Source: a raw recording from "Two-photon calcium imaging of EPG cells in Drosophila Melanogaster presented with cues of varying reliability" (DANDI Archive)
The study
The authors image EPG neurons, the head-direction (compass) cells of the Drosophila central complex, while flies receive direction cues (visual stripe and/or wind) of varying reliability, to ask how cue reliability shapes the head-direction signal and how cues are combined and learned.

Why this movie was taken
It is one of many recordings and was not chosen for what it shows. A head-fixed adult female (fly 65, 60D05/GCaMP7f) walks on an air-supported ball while a bright stripe rotates around her in open loop, regardless of her turns; the stripe's speed, direction and position are not recorded. GCaMP7f brightens with calcium, a proxy for activity. The protocerebral bridge, where EPG axons tile a row of glomeruli, runs across the frame. Top: two-photon fluorescence, mean of 12 planes. Bottom: same view, rise above each pixel's 20th percentile in the clip; leftover brain movement also appears there. Rigid in-plane motion correction and smoothing were applied; bleaching was not corrected. 138 frames, two volumes averaged per frame, about 0.22 s apart, 0 to 29.88 s. Scale not recorded; the view is rotated and may be mirrored. Depth is lost. Ball heading was logged separately.

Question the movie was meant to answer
How, if at all, does activity along the bridge change over time while the stripe rotates and the fly walks?

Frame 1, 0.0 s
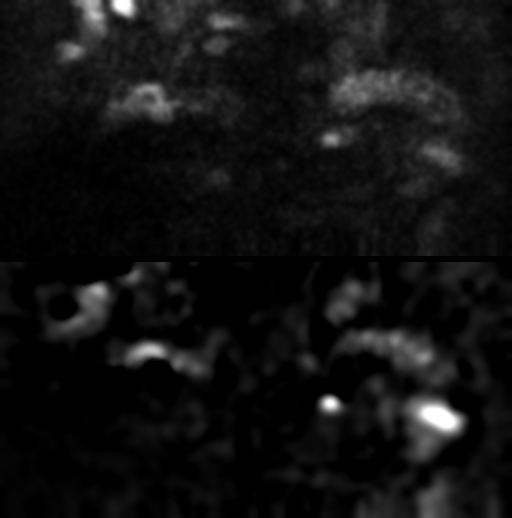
EPG neurons form the fly's compass. Each one takes input in a wedge of the ring-shaped ellipsoid body and sends an axon to one glomerulus of the protocerebral bridge. From other work, recurrent excitation and broad inhibition hold a single bump of activity on the ring. Because the wedges project to both halves of the bridge, that bump appears there as two peaks, one per half, which shift along the glomeruli as the heading estimate turns. Inhibitory ring neurons bring in visual cues, and PEN neurons push the bump using the fly's own turning [PMC5440168]. The bridge is a ring cut open, so a bump leaving one end of a half re-enters at the other. Here the stripe rotates independently of her turns, so the two inputs can conflict, and the bump may follow either one, compromise or drift.

At the start, GCaMP7f outlines a long arch of axon terminals in one half of the bridge and a shorter, patchier segment in the other. Calcium is modestly raised along much of the arch, more toward its outer part, and in the patchier segment, without a clean matched pair of peaks. The strongest rise, a compact patch just beyond the arch's outer end, is probably not EPG activity: the same patch opens another recording of this fly, which points to tissue out of place as scanning begins. I would not assign a heading yet.

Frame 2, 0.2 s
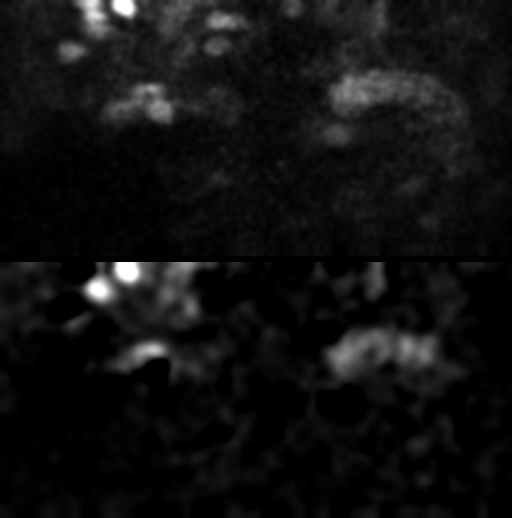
The compass signal has not clearly moved. The main change looks like the brain shifting rather than the EPG neurons changing their firing. The compact patch beyond the arch's outer end went from the strongest rise to almost nothing in one 0.22 s step, while the small bright spot near the arch's inner end blurred and lost its rise. GCaMP7f usually takes a few hundred milliseconds to dim after calcium falls, so a loss this abrupt in two separate places fits tissue shifting, probably in depth, which in-plane correction cannot remove.

Along the arch, the rise now fills its inner end as well as the outer part, still broad and without one clear peak. Those inner terminals may be gaining calcium, but returning alignment could do the same. The other half still shows a rise along one edge only, so displacement persists there.

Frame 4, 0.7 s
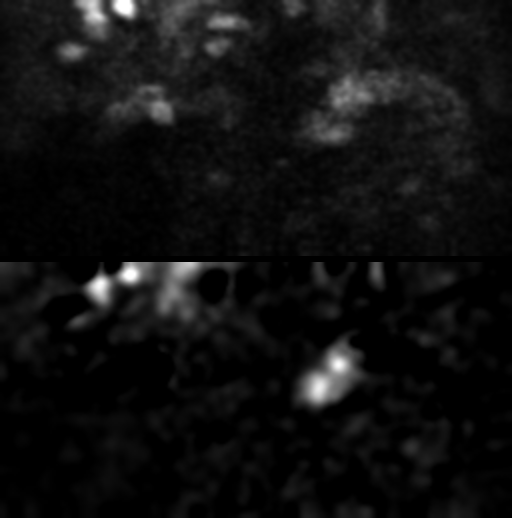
EPG activity now looks like a local bump in the inner glomeruli of the arched half. By 0.4 s the calcium rise is concentrated at the arch's inner end, with a weaker neighbour further inward. By 0.7 s that neighbour has brightened to match it, and the raw fluorescence there has spread beyond the small spot seen earlier. Gradual recruitment of the adjacent terminals, while the first stay active, fits a bump widening or edging toward the midline, probably as the heading estimate turns. Whether the stripe or her own turning drives it cannot be told here.

The rises along the outer arch and the other half's edge vanished in a single step, so much of that earlier broad signal was probably displacement. A depth shift could also have revealed some of the inner signal, though its growth over two frames favours calcium. The patchier half shows no clear partner peak. With a bump this far inward, the partner should lie toward that half's outer end, which may be dim or poorly captured.

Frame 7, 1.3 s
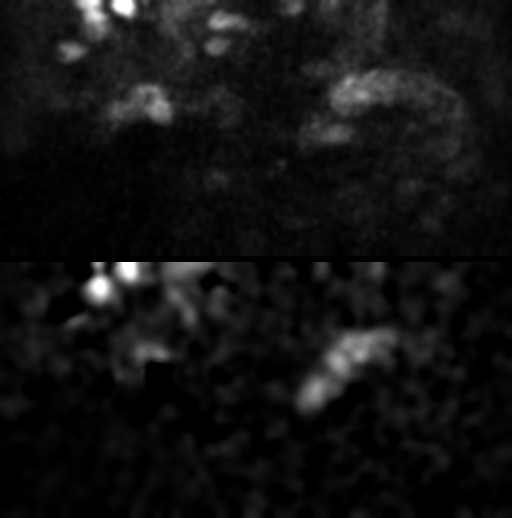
The EPG bump no longer appears to be edging toward the midline; activity is now spreading outward along the arch. At 0.9 s the glomerulus at the arch's inner end became the strongest while its inward neighbour stayed active, and by 1.1 s both had weakened. By 1.3 s the calcium rise runs from that dimmer neighbour well up onto the arch, as a broader, lower band. The lingering inner signal may partly be slow GCaMP7f decay, while newly recruited outer terminals probably mark a turning heading estimate.

The other half now brightens too, in raw fluorescence as well as in the rise. A partner peak there is plausible, since the two peaks shift the same way across the bridge: as one moves outward, the other should move in from its outer end. But both new signals appeared in one step, and that half's rise has a sharp lower cut-off, so displacement may contribute. Whether stripe or turning drives this remains unknown.

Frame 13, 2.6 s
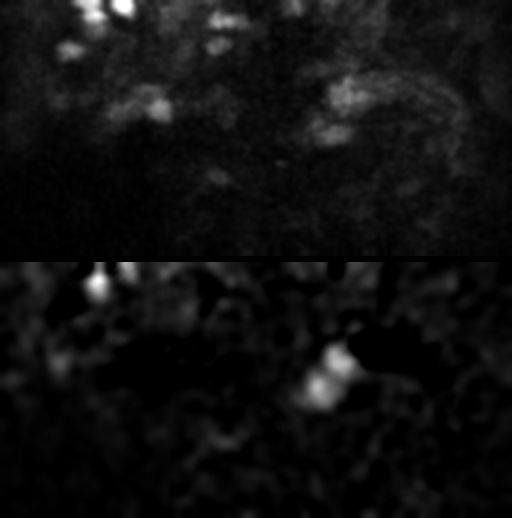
The EPG bump has settled back onto the two innermost glomeruli of the arched half, so the outward spread at 1.3 s was brief, and calling it a turning heading estimate was premature. The calcium rise left the outer arch within one frame, and by 2.0 s it was centred on the glomerulus at the arch's inner end, with its inward neighbour dim. That neighbour then brightened over three frames to nearly match it at 2.6 s, much as at 0.7 s. Gradual regrowth beside a persisting peak favours recurrent excitation holding a local bump that edges inward, with little net change in heading.

The outer arch and most of the other half now sit at their floor. Broad inhibition away from the bump would do this, though a depth shift could dim both together. The earlier rise in the other half faded, so it was probably not a stable partner peak. Terminals near that half's outer end, where a partner is expected, have brightened smoothly to about a third above their own low baseline. They look faint because few axons, or little of their depth, are captured there. This is a plausible partner, though so smooth a climb could also be slow tissue drift.

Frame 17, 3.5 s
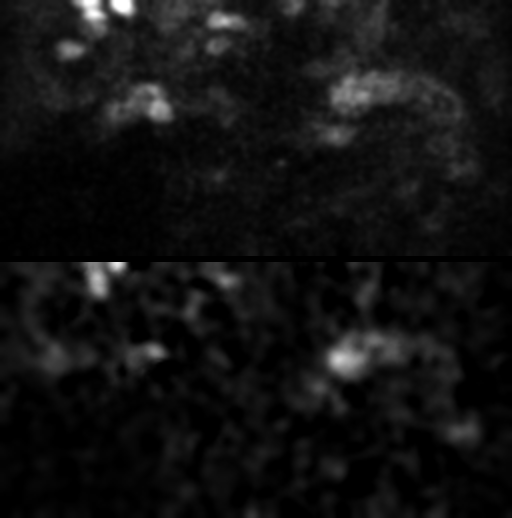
The EPG bump reverses and moves outward along the arched half, this time in steps that look more like a real shift than the jump at 1.3 s. The inward neighbour and the glomerulus at the arch's inner end both dim at 2.8 s. By 3.1 s the arch's inner end dominates, and by 3.3 to 3.5 s a weaker calcium rise extends onto the next part of the arch while the inward neighbour stays faint. Dimming behind and recruitment ahead fit an attractor bump pushed by about one glomerulus, so the inward drift at 2.6 s did not last.

In the other half, the faint outer spot has persisted throughout at about a third above its baseline, which modestly strengthens it as the partner peak. A new rise closer to the midline has the direction expected of a moving partner, but it is thin and edge-like, so displacement may contribute. A patch at the arch's outermost end grows over four steps from 2.8 s. This may be real: on the ring, a half's outermost and innermost glomeruli are neighbours, and in another recording of this fly the two light together. Stripe and turning remain indistinguishable as drivers.

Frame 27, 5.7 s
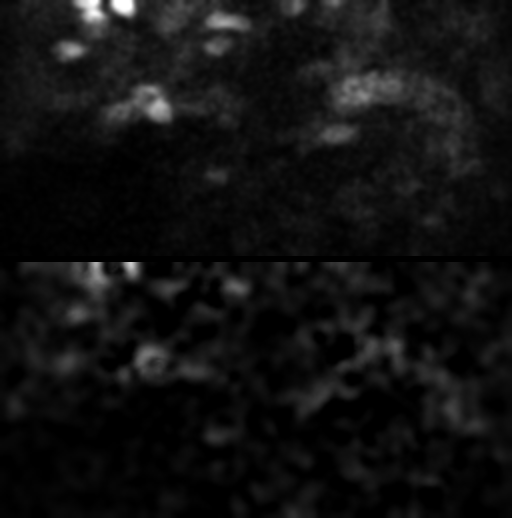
The EPG bump moves back toward the midline and then largely loses strength. By 4.1 s the calcium rise has withdrawn from the outer arch, and at 4.6 s it is shared between the glomerulus at the arch's inner end and its inward neighbour. The outward shift I described at 3.5 s was therefore another brief excursion.

From 4.6 to 5.2 s the peak fades at a pace compatible with GCaMP7f decay, leaving by 5.7 s only a weak, patchy rise along the arch. In other work, EPG activity is weaker when flies stop walking, but the ball log shows this fly still turning, by nearly 40 degrees between 4 and 5 s and 10 degrees in the next second, so a full stop is unlikely. A cue moving too fast or trusted too little could also lower the bump. So could a bump spread thinly between glomeruli as it moves, since the inner terminals dim while the outer limb brightens slightly. The ring-shaped rise in the other half looks like misalignment around a bright spot, and the faint outer-end patch there persists, so a jump in heading is not established.

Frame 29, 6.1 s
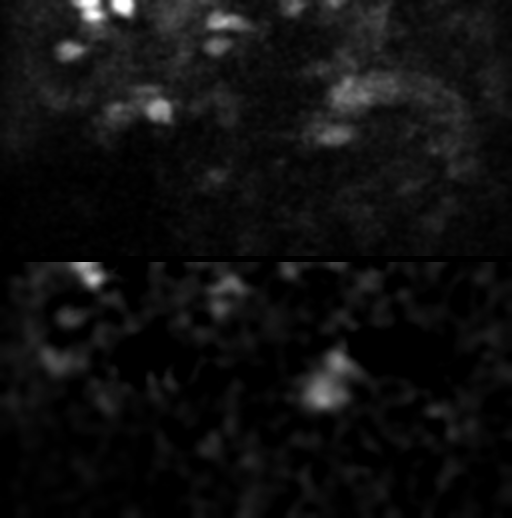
The EPG bump re-forms at the inner end of the arched half, now weighted toward the midline. At 5.9 s calcium rises around the inward neighbour while the arch's inner end shows only a faint rise. By 6.1 s both are brighter and the neighbour still leads. Return to nearly the same glomeruli suggests the heading estimate changed little across the dip, so the jump I considered at 5.7 s looks less likely. Either recurrent excitation rebuilt a weakened bump, or it was partly hidden by tissue movement. The new rise lies toward the midline side of the raw spot, so a small displacement may exaggerate the inward shift.

The rest of the arch and the inner part of the other half drop to their floor in one step, as inhibition or a depth change would cause. A weak patch strengthens near the other half's outer end, about where a partner peak belongs, but it remains tentative.

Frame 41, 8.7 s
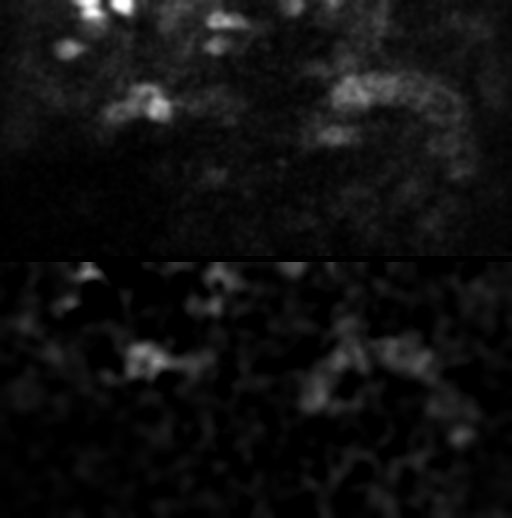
The EPG bump makes another short outward excursion, returns, and then swings outward again with a broad, weak rise in both halves of the bridge. From 6.5 to 7.4 s the lead passes in graded steps from the inward neighbour to the glomerulus at the arch's inner end, as expected of an attractor bump moving about one glomerulus. It fades and stretches onto the arch at 7.9 s, yet by 8.3 s both inner glomeruli are active again. The inward phases now fall near 0.9, 2.6, 4.6, 6.5 and 8.3 s, so the bump has been swinging about every 2 s. A regular beat is hard to explain by random drift. It would suit a stripe that circles her in about that time, or rhythmic turning by the fly.

By 8.7 s the calcium rise extends along the outer arch while the other half brightens, including in raw fluorescence. The cell bodies outside the bridge barely change, so a depth shift is not the likeliest cause. Old inner terminals still decaying while new outer ones brighten would make one swinging bump look this broad. The tentative partner patch at the other half's outer end has faded, weakening that identification.

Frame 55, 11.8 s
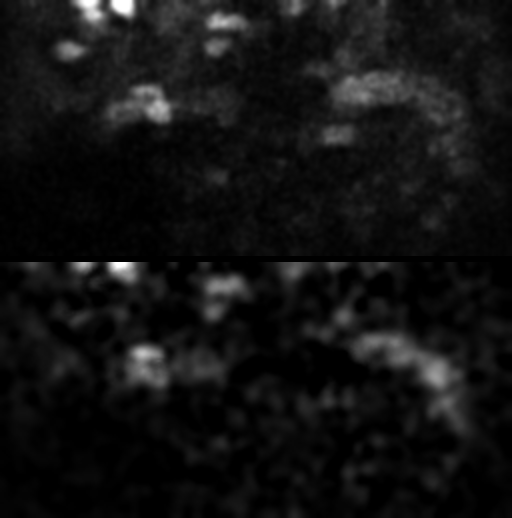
The EPG bump retreats to the midline side, then makes its largest outward move so far along the arched half. The calcium rise sits on the arch's crown at 9.2 s, spreads back inward by 9.8 s, and is confined to the inward neighbour at 10.3 to 10.7 s. By 11.1 s that glomerulus has dropped to its floor and crown and shoulder lead; by 11.8 s the peak has reached the arch's outer shoulder. This is probably not a slide outward: at 10.7 to 10.9 s the outer limb brightens first, while the arch's inner end, which lies on the direct path, falls to its floor. The bump either jumped or crossed the join of the ring, where the innermost and outermost glomeruli are neighbours.

The other half rises with the arch at 9.2 s, is near its floor at 10.3 to 10.7 s, then returns, extending clearly toward the midline by 11.1 s. That is the position expected of a partner peak, and switching together is what paired peaks should do. The cell bodies change much less. The ball log shows the same heading at 10 and 11 s, so a sustained turn by the fly did not cause the move; the stripe or an attractor jump is likelier.

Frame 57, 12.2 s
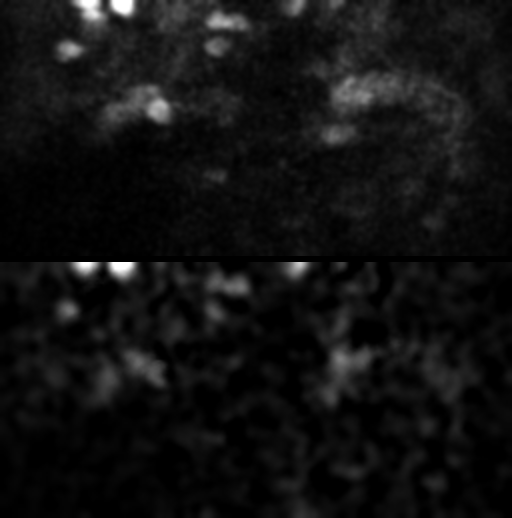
The EPG bump slides back toward the midline, so the large outward move at 11.8 s was short-lived and does not establish a sustained turn. At 12.0 s the calcium rise still spans the arch, but its outer shoulder weakens as the crown and inner end gain. By 12.2 s the shoulder and crown are nearly at their floor, and a weaker peak remains at the arch's inner end, with a faint extension toward the inward neighbour. Outer loss over about 0.4 s is within reach of GCaMP7f decay, so activity probably did return inward.

In the other half, the rise nearest the midline disappears by 12.2 s and a faint one appears further out. A partner peak should shift that way, giving slightly better support for paired movement. However, the raw spots there change shape and some cell bodies outside the bridge brighten, so a depth shift could exaggerate both changes. The lower overall rise may reflect that, or a weaker bump.

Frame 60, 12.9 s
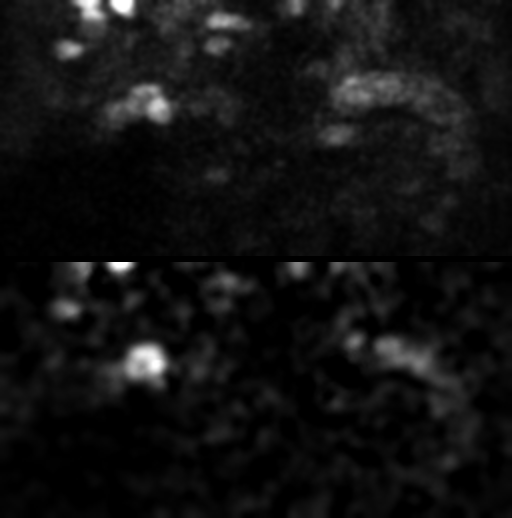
The EPG bump swings outward again along the arched half, and its partner peak re-forms in the other half. At 12.4 s the arch's inner end is still active while a weak rise starts further out. By 12.6 s the lead has passed to the crown and outer shoulder, where a band of calcium persists at 12.9 s, with only a small spot left at the inner end. The inward return I described at 12.2 s was therefore brief.

In the other half, one compact patch strengthens at every step from 12.2 s, passing the level it had at 11.6 s, while the weaker rise on its outer side fades slightly by 12.9 s. That shift toward the midline is what a partner peak should do as the arch's peak moves outward. Graded growth, without matching brightening of the cell bodies, favours calcium over displacement, though the patch's slightly hollow centre suggests some misalignment. The heading estimate has probably turned, but whether the stripe or her own turning drove it remains unknown.

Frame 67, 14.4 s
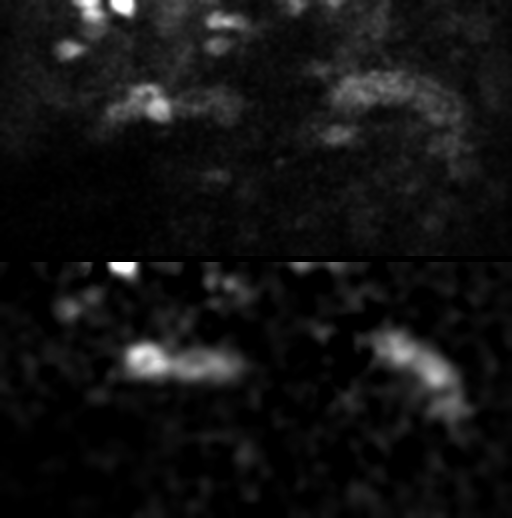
The EPG bump makes its clearest paired move so far, with both peaks shifting the same way along the bridge. Until 13.5 s the arched half wavers, with calcium slipping back toward the crown and inner end. From 14.0 s it advances to the outer shoulder, and by 14.4 s it reaches the outer limb while the inner end falls to its floor. Over the same second, the other half recruits terminals progressively toward the midline, and these brighten in raw fluorescence too.

Graded growth in both halves, without matching brightening of the cell bodies, strengthens the partner-peak reading from 12.9 s and makes displacement a poor overall explanation. The heading estimate has probably turned by about one or two glomeruli. Relative to their own baselines, the midline-side terminals now lead, up by more than half against about a quarter for the older patch. That peak has therefore really moved; the older patch only looks strongest because it is the brighter structure. A shift like this suits either the rotating stripe or a turn by the fly, whose logged heading swings back by nearly 40 degrees between 14 and 15 s.

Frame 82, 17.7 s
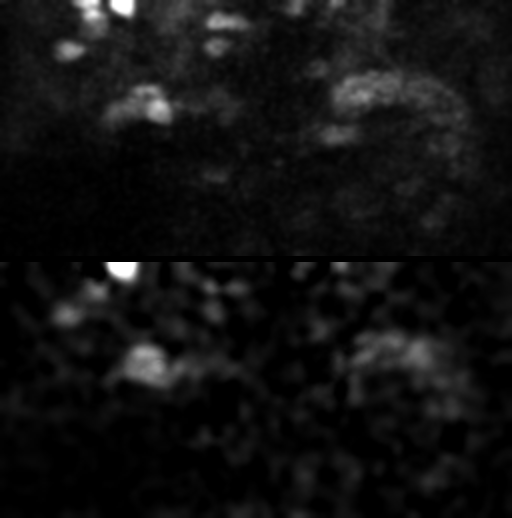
The EPG compass holds its new position for nearly 3 s, the longest stable paired bump so far, and then both peaks weaken. Until 17.2 s calcium stays high from the arch's crown to its outer shoulder, and in the other half across the older patch and its midline-side extension. Recurrent excitation with broad inhibition probably sustains this state. Both peaks still pulse together: around 15.9 s the shoulder and the midline-side terminals lose about a third of their rise and then regain it, close to the 2 s beat of the earlier swings. Her logged heading turns by about 45 degrees from 15 to 18 s, so the bump is not simply copying her turns.

By 17.7 s the arch's rise is dimmer, its shoulder peak has faded and weak activity reaches back toward the inner end. In the other half the midline-side terminals lose most of their signal, also in raw fluorescence, leaving the older patch. These changes suit a weakening bump starting to return. The drop is quick but within reach of GCaMP7f decay, and the cell bodies outside the bridge change little, so a depth shift is less likely. She was still turning, so standing still is a poor explanation; a rhythmic drive in its opposite phase would fit.

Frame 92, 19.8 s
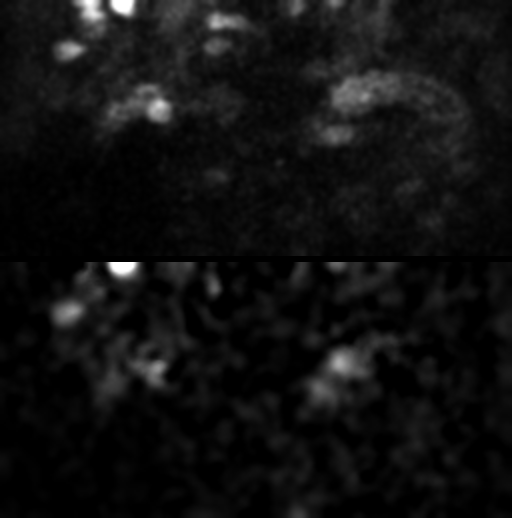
The EPG compass makes a paired excursion and then swings back, so the start of a return that I read at 17.7 s was premature. From 18.1 to 18.8 s, calcium in the arched half extends from the shoulder down the outer limb, while terminals on the midline side of the other half re-brighten. Both peaks also regain strength, so the dip was brief. By 19.2 s the arch's crown has joined in and the midline-side terminals are fading. By 19.4 s the outer limb weakens, and by 19.8 s activity sits on the arch's inner end and its inward neighbour.

In the other half the older patch shrinks and a faint rise appears toward its outer end, as a returning partner should. The graded, matched reversal supports a real heading shift, although the ragged patch suggests that misalignment sharpens the last step. The out-and-back movement again takes about 2 s. It does not exclude a stripe turning steadily one way: on a ring cut open and blurred by slow GCaMP7f, a bump pulled round repeatedly could look like a swing. Her own turning or attractor drift could also contribute.

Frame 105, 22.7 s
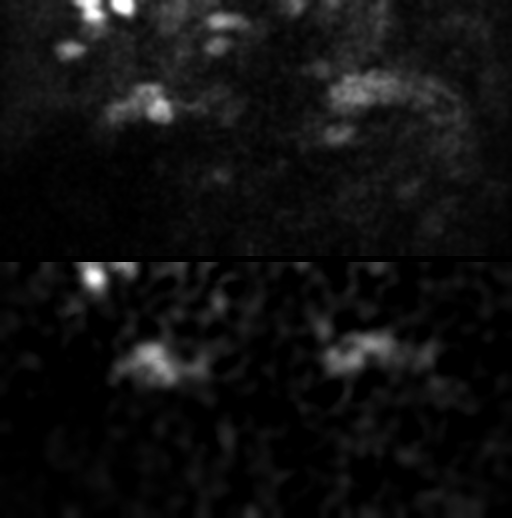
The EPG compass swings through another out, in and out cycle, so the return at 19.8 s was brief. By 20.3 s the inward neighbour is fading and calcium stretches onto the arch's crown, and at 20.7 to 21.4 s only a weak band remains from crown to shoulder. Over the same time the older patch in the other half strengthens. By 21.8 s the arch's inner end and its neighbour lead again, while the other half shrinks to a small spot with a faint rise toward its outer end, as a returning partner should.

By 22.7 s calcium spreads to the crown and more weakly to the shoulder, and the other half re-brightens with an extension toward the midline. The paired direction supports a heading shift, but the cell bodies' rises rearrange in this step, so displacement probably exaggerates it. The inward phases at 19.8 and 21.8 s keep the 2 s beat of the first 12 s. Such regularity fits a periodic drive, probably the circling stripe, better than free attractor drift; a matching rhythm in her own turning is not excluded.

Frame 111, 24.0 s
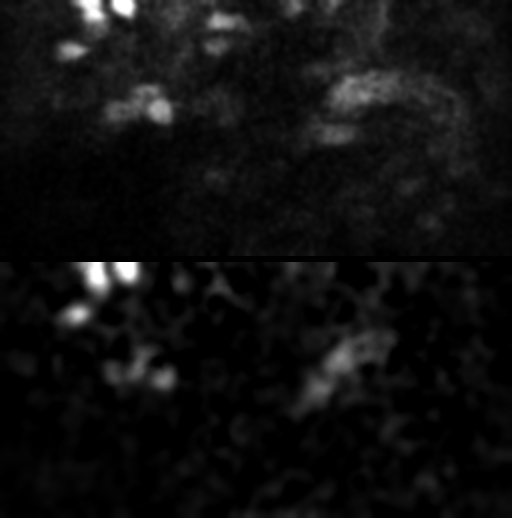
The EPG bump swings back toward the midline, ending the outward phase of 22.7 s after less than a second. Until 23.3 s calcium stays high on the arch's crown, reaching variably to the shoulder, while the other half's patch remains strong. At 23.6 s the lead passes to the arch's inner end, and by 24.0 s the shoulder is at its floor and activity runs from the inner crown to the midline side of the inward neighbour. Graded recruitment inward with loss behind fits a moving attractor bump.

The other half dims and breaks into small spots, one toward its outer end. A returning partner should move that way, but the outer spot does not clearly gain signal, so this is weak support. Several cell bodies outside the bridge brighten progressively from 23.3 s. Those could be EPG somata gaining calcium, but a slow depth shift would also explain them and the fragmented patch, and may exaggerate the swing. The inward phase again comes about 2 s after the last, as a periodic drive would produce.

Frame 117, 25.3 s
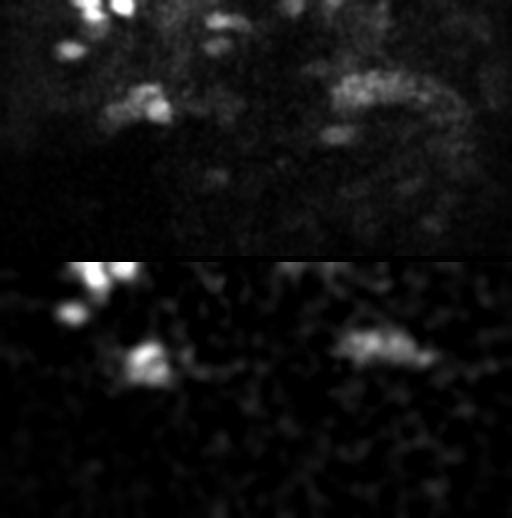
The EPG bump swings outward along the arched half again, and its partner in the other half re-forms with it. Until 24.2 s the inward neighbour stays as active as the arch's inner end. It then fades in steps, leaving the inner end leading by 24.6 s. Both peaks are weak around 24.6 to 24.9 s, then recover together, and by 25.3 s calcium runs from the crown to the shoulder while the inner end has mostly lost its rise.

In the other half the small spots give way to one strong patch over the last two steps, with its outer side at the floor, as a partner moving toward the midline should look. The cell bodies outside the bridge stay bright throughout, so the depth shift I suggested at 24.0 s is a weaker explanation for the fragmented patch. The brief dip could be a bump losing strength as it moves, or calcium decaying before new terminals brighten. Her logged heading drifts steadily one way from 22 to 26 s, by about 70 degrees, while the bump goes in and out, so net turning by the fly does not explain the swing.

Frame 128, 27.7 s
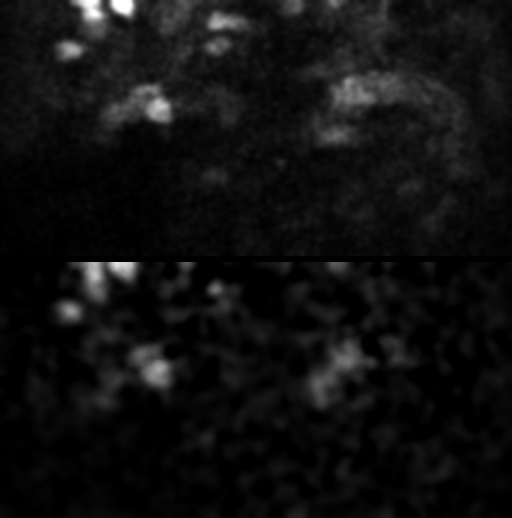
The EPG compass holds its outward position for over 1.5 s, then weakens and slips back toward the midline. Until 26.8 s the calcium rise in the arched half stays mainly between crown and shoulder, while the partner patch in the other half remains strong. The inward spread at 25.7 s, with a matching outer extension in the other half, reversed within half a second and is too brief to call a turn. At 27.0 s both peaks take one more step the same way, the arch toward its shoulder and outer limb and the other half toward the midline.

At 27.3 s the arch's rise is faint and reaches back to its inner end. By 27.7 s a weak peak joins the inner end to the midline side of the inward neighbour, and the shoulder is nearly at its floor. The other half's patch dims, with a faint rise on its outer side, as a returning partner should show. Both peaks losing strength together suggests a weaker bump, or one caught between positions. However, the inward neighbour's one-sided rise and slightly dimmer cell bodies mean displacement may contribute.

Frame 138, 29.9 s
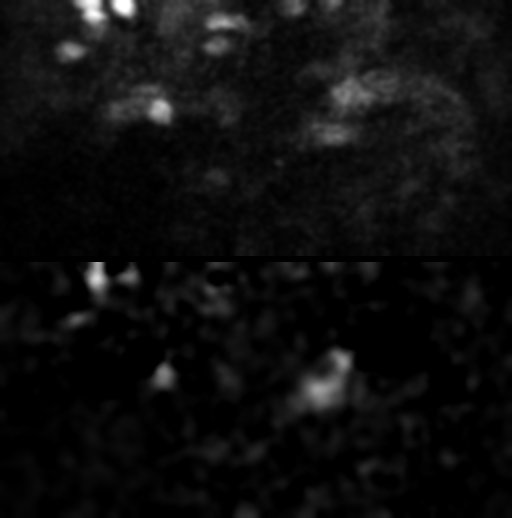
The EPG compass makes one more outward swing and then returns toward the midline, ending on nearly the same inner glomeruli where it first settled. By 28.4 s the arch's inner end and its inward neighbour have lost most of their calcium rise and a weak one remains near the shoulder, while the partner patch in the other half brightens and widens. The return I read at 27.7 s was therefore brief. From 28.8 s the partner shrinks step by step. The arch's innermost glomeruli recover from 29.2 s, and by 29.9 s the inward neighbour leads, with the outer arch at its floor.

These opposite, graded changes fit a bump moving on the ring, but no clear outer-end partner appears. The cell bodies also dim from 29.4 s, so a depth shift may exaggerate the ending. Across 30 s the inner glomeruli have been revisited again and again at about 2 s intervals, and the outer arch and the other half take the opposite phase. That beat suggests a periodic drive, most simply the rotating stripe, pulling the bump without fully capturing it. Whether each cycle is a swing or a full turn is not resolved, and proof needs the stripe record and a finer ball record.

